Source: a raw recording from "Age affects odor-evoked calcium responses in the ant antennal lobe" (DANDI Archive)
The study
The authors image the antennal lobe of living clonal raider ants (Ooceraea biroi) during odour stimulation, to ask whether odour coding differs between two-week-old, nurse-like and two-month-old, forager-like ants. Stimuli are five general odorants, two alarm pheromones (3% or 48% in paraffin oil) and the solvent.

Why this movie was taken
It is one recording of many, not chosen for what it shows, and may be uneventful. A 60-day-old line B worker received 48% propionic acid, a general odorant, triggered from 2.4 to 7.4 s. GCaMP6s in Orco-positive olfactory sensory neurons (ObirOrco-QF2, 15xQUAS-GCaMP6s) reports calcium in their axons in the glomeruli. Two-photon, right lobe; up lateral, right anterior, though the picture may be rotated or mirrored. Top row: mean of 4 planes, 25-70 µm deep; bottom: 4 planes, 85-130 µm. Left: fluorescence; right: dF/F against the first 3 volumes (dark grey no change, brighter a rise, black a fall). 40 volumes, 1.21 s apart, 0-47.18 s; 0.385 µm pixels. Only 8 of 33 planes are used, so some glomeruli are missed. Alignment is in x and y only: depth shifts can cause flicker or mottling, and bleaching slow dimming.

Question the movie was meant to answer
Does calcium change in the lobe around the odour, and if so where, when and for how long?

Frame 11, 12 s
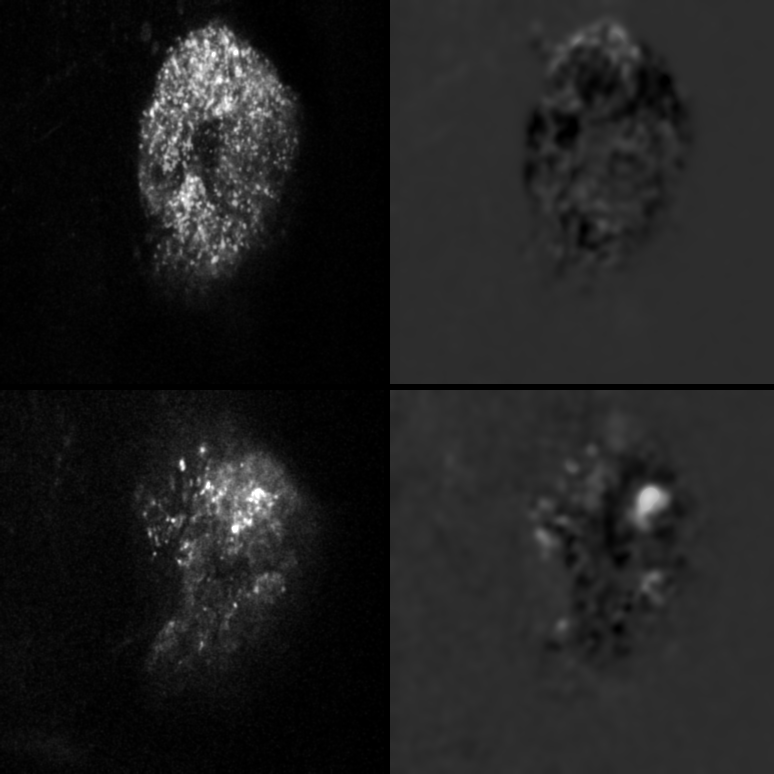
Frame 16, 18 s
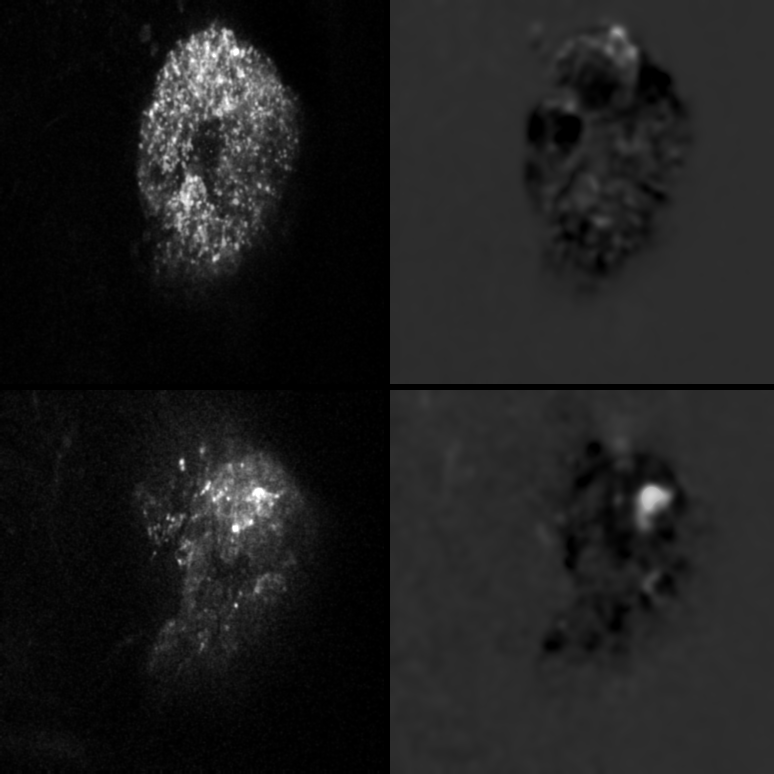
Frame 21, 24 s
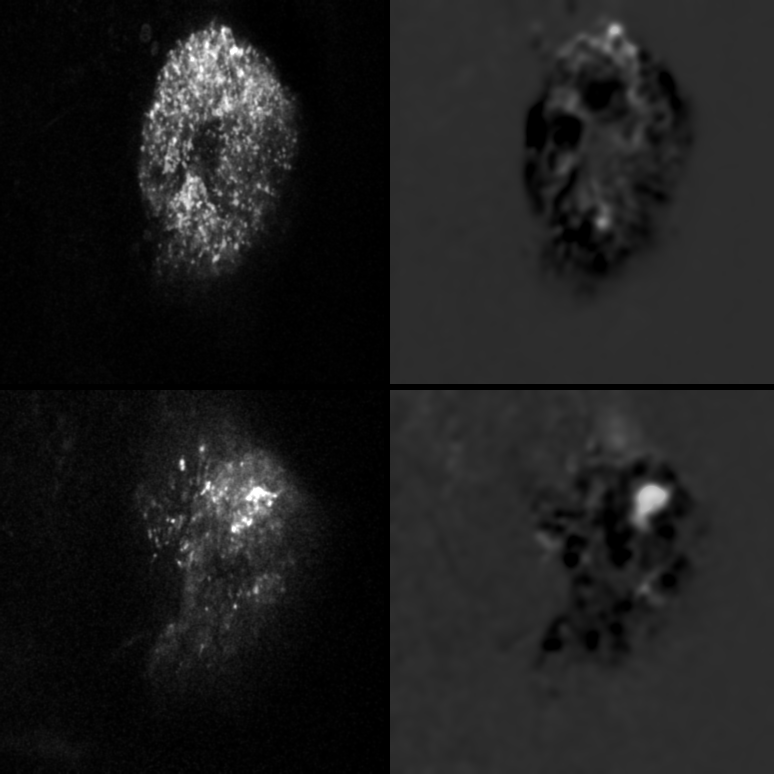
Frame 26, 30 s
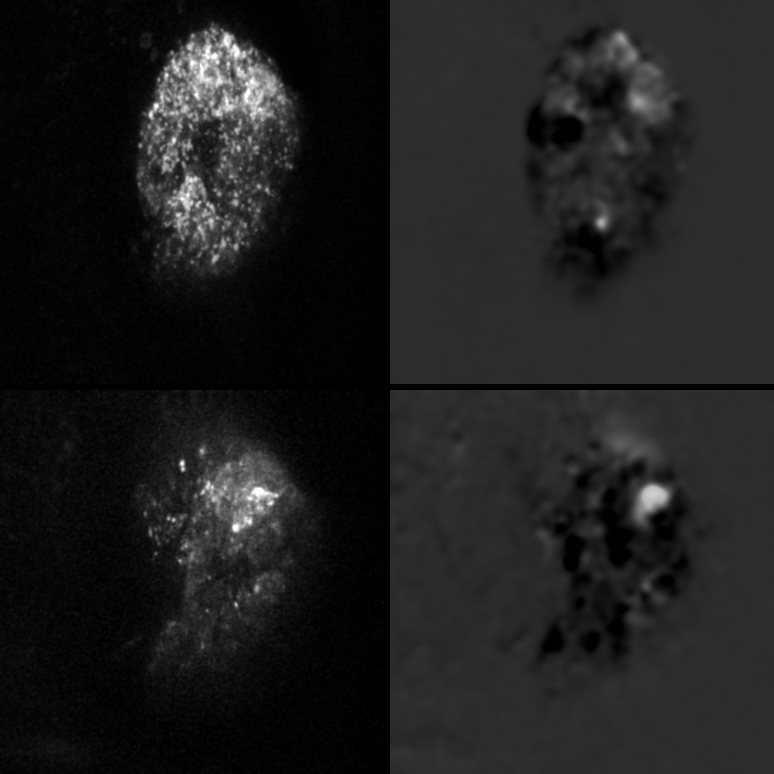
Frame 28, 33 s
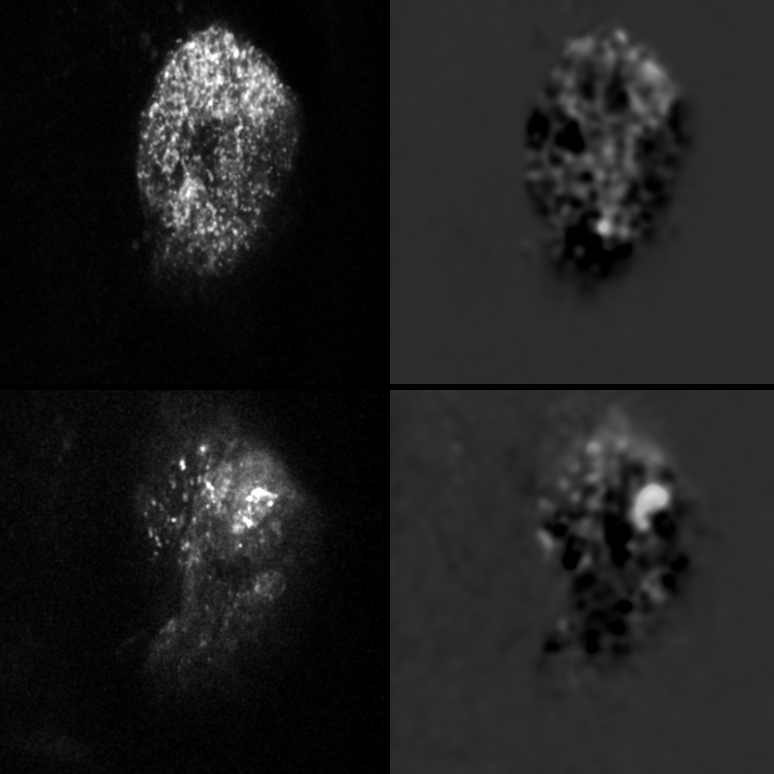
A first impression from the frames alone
Orco-positive axons of one deep glomerulus start loading about when the odour ends and stay loaded for nearly 40 s. Seen: dF/F is only just above flicker at 8 s, is clear at 10 s, is largest at about 15-35 s, and drops to a weaker level that lasts to the end; the puncta also brighten in raw fluorescence. Known: GCaMP6s decays over about a second or more, so one brief calcium load would not last this long. Inference: these axons keep firing, or keep calcium high at their terminals. Retained acid, slow receptor deactivation, an internal pH effect or an offset response could be the cause. The notes say the same site started earlier, during odour, in a second propionic acid trial in this ant, so the delay varies. That argues against a pure offset response.

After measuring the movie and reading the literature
Slow, long-lasting acid response in one ant
In one ant, a small spot of smell-nerve endings brightened in both of two trials with a five-second puff of propionic acid and was still brighter than before when each recording ended about 40 seconds later, but the start came after the puff in only one trial, the later ups and downs mostly follow brain movement, and such long after-responses are already known in insects.

No solvent movie, odour measurement at the antenna, spike recording or full-depth registration was available, so the cause of this signal is untested. What is seen concerns one site in one ant.

Receptor-neuron axons at a deep anterior-lateral spot brighten after propionic acid in 2 of 2 trials and remain above baseline to the last volume. Here the raw signal is 0.03 at 7.3 s, 0.13 at 8.5 s, 0.48 at 9.7 s, peaks at 1.24 at 15.7 s and is about 0.5 at the end while the lobe dims. In 1 of 1 trial with 4-methyl-3-heptanone the site stays flat to slightly negative. Drift in the plane is about one pixel.

The displayed picture averages four planes 15 um apart. That averaging could merge neighbouring glomeruli, so 'one glomerulus' is inferred from size, and it mixes plane times within each 1.21 s volume. It cannot plausibly create a localised doubling in both trials, but with depth movement it does shape the time course. An index of depth from the rest of the image follows the plateau's fluctuations (r = -0.95; other trial -0.98). Correcting for it leaves a smooth decline and largely removes the 37-39 s step. Slow drift is not corrected, and a nearby shallow spot brightens as this one dims, so the decay rate is not secure.

A start tied to odour end holds in 1 of 2 trials. The other trial is at 0.27 by 4.8 s. Here the patch/ring ratio is already 0.085 at 7.3 s. A pure offset response is unlikely, as the first reader argued. Continued firing, retained acid, slow receptors and persistent terminal calcium remain possible. Methods place the peak window after the valve closes, which makes slow delivery plausible, but a weak second site does not shift with the 4 s latency change.

Other ants do not establish generality. One of two given propionic acid responds weakly and briefly; the other has a long bright spot beside a dark one, which may be movement. A 3-hexanone movie shows a slow response that nearly returns by 47 s, so slowness is not unique to the acid.

The source paper reports propionic acid responses, including G4, and sums responses to frame 40, but the passages read do not describe this timing. The nearest paper opened shows fly receptor neurons firing for minutes after brief odours. What is left as new is a single-ant example with variable latency.

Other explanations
1) Depth motion makes the rise: about 3%. Against: localised doubling, 2 of 2 PA trials at the registered site, flat with the other odour. For: it explains most plateau fluctuation and the 37-39 s step, and in the other trial the index also correlates during frames 1-8 (r = -0.93), so onset there is not independent of focus. A shallow spot near the patch brightens as the deep patch dims (main 36-39 s; other trial 23-30 s), as an axial shift would give, so part of the late decline may be movement.
2) Pure offset response: about 5%. For: clear rise at 8.5 s here. Against: 0.27 at 4.8 s in the other trial, 0.70 at 6.0 s.
3) Spontaneous or air-flow event: about 12%. Against: 2 of 2 PA trials and not the alarm pheromone trial with the same valve switching. For: two trials, variable start, no solvent movie.
4) Direct acid or pH effect: about 10%. Acidification dims GCaMP (established knowledge), opposite to this rise; an acid-gated effect in one neuron class is not excluded.
5) Long-lasting terminal calcium without spiking: not separable; axonal calcium and antennal firing diverge in flies (PMC6581506).

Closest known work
PMC4735300 (opened), nearest: fly Or42b neurons fire for minutes after a 0.5 s pulse of some odorants (nearly 220 s for methyl propionate). Same: Orco-class receptor neurons greatly outlasting a brief, specific odour. Differs: fly, spikes, prompt onset, ester at 1%.
PMC5960692 (opened): fly ORN axon calcium classed as on, off and prolonged after 10 s odours. Same compartment and indicator family; differs in species and in describing post-odour effects over seconds.
PMC2841603 (opened): Camponotus glomeruli, some peaks after odour end, slow returns over seconds. Differs: projection neurons, 1 s stimuli.
PMC6581506 (opened): fly ORN axon calcium sustained during 2 min stimulation; stimulus continues there.
PMC11265976 (opened): source; this site's kinetics not described in passages read.
PMC13733831 (opened, abstract-length only): spontaneous OSN events in clonal raider ant pupae.
PMC10334690 (guessed id, not in the collection): unverified. PMC6890726, PMC12758820 (search hits, not opened): stimulus control.
Left as new: one example in one ant, with PA, of axonal calcium lasting to the end of the clip and a latency that differed by about 4 s between two trials.

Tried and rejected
Focus as sole cause of the rise: rejected; accepted for most later fluctuation. In-plane drift and duplicate frames: excluded. Clipping cannot create the rise but may flatten it. Additive focus correction: gave 0.26 at 7.3 s here and unsettled the other trial's baseline (SD 0.26); multiplicative version gave 0.20 at 7.3 s. Both point to a start before odour end, but are extrapolations. Crescent site as odour clock: too weak, and does not support a delivery shift. Focus swap between shallow and deep layers: NOT rejected for the late period; shallow disc is about 13 px away and its late rise mirrors the deep fall in both PA trials of this ant. The same late shallow rise occurs in 4 of 4 PA movies (0.12-0.88 at the end) and not with 4-methyl-3-heptanone (-0.29), untested for depth motion, so I make no claim from it. Literature searches for supersustained responses found nothing closer than PMC4735300.

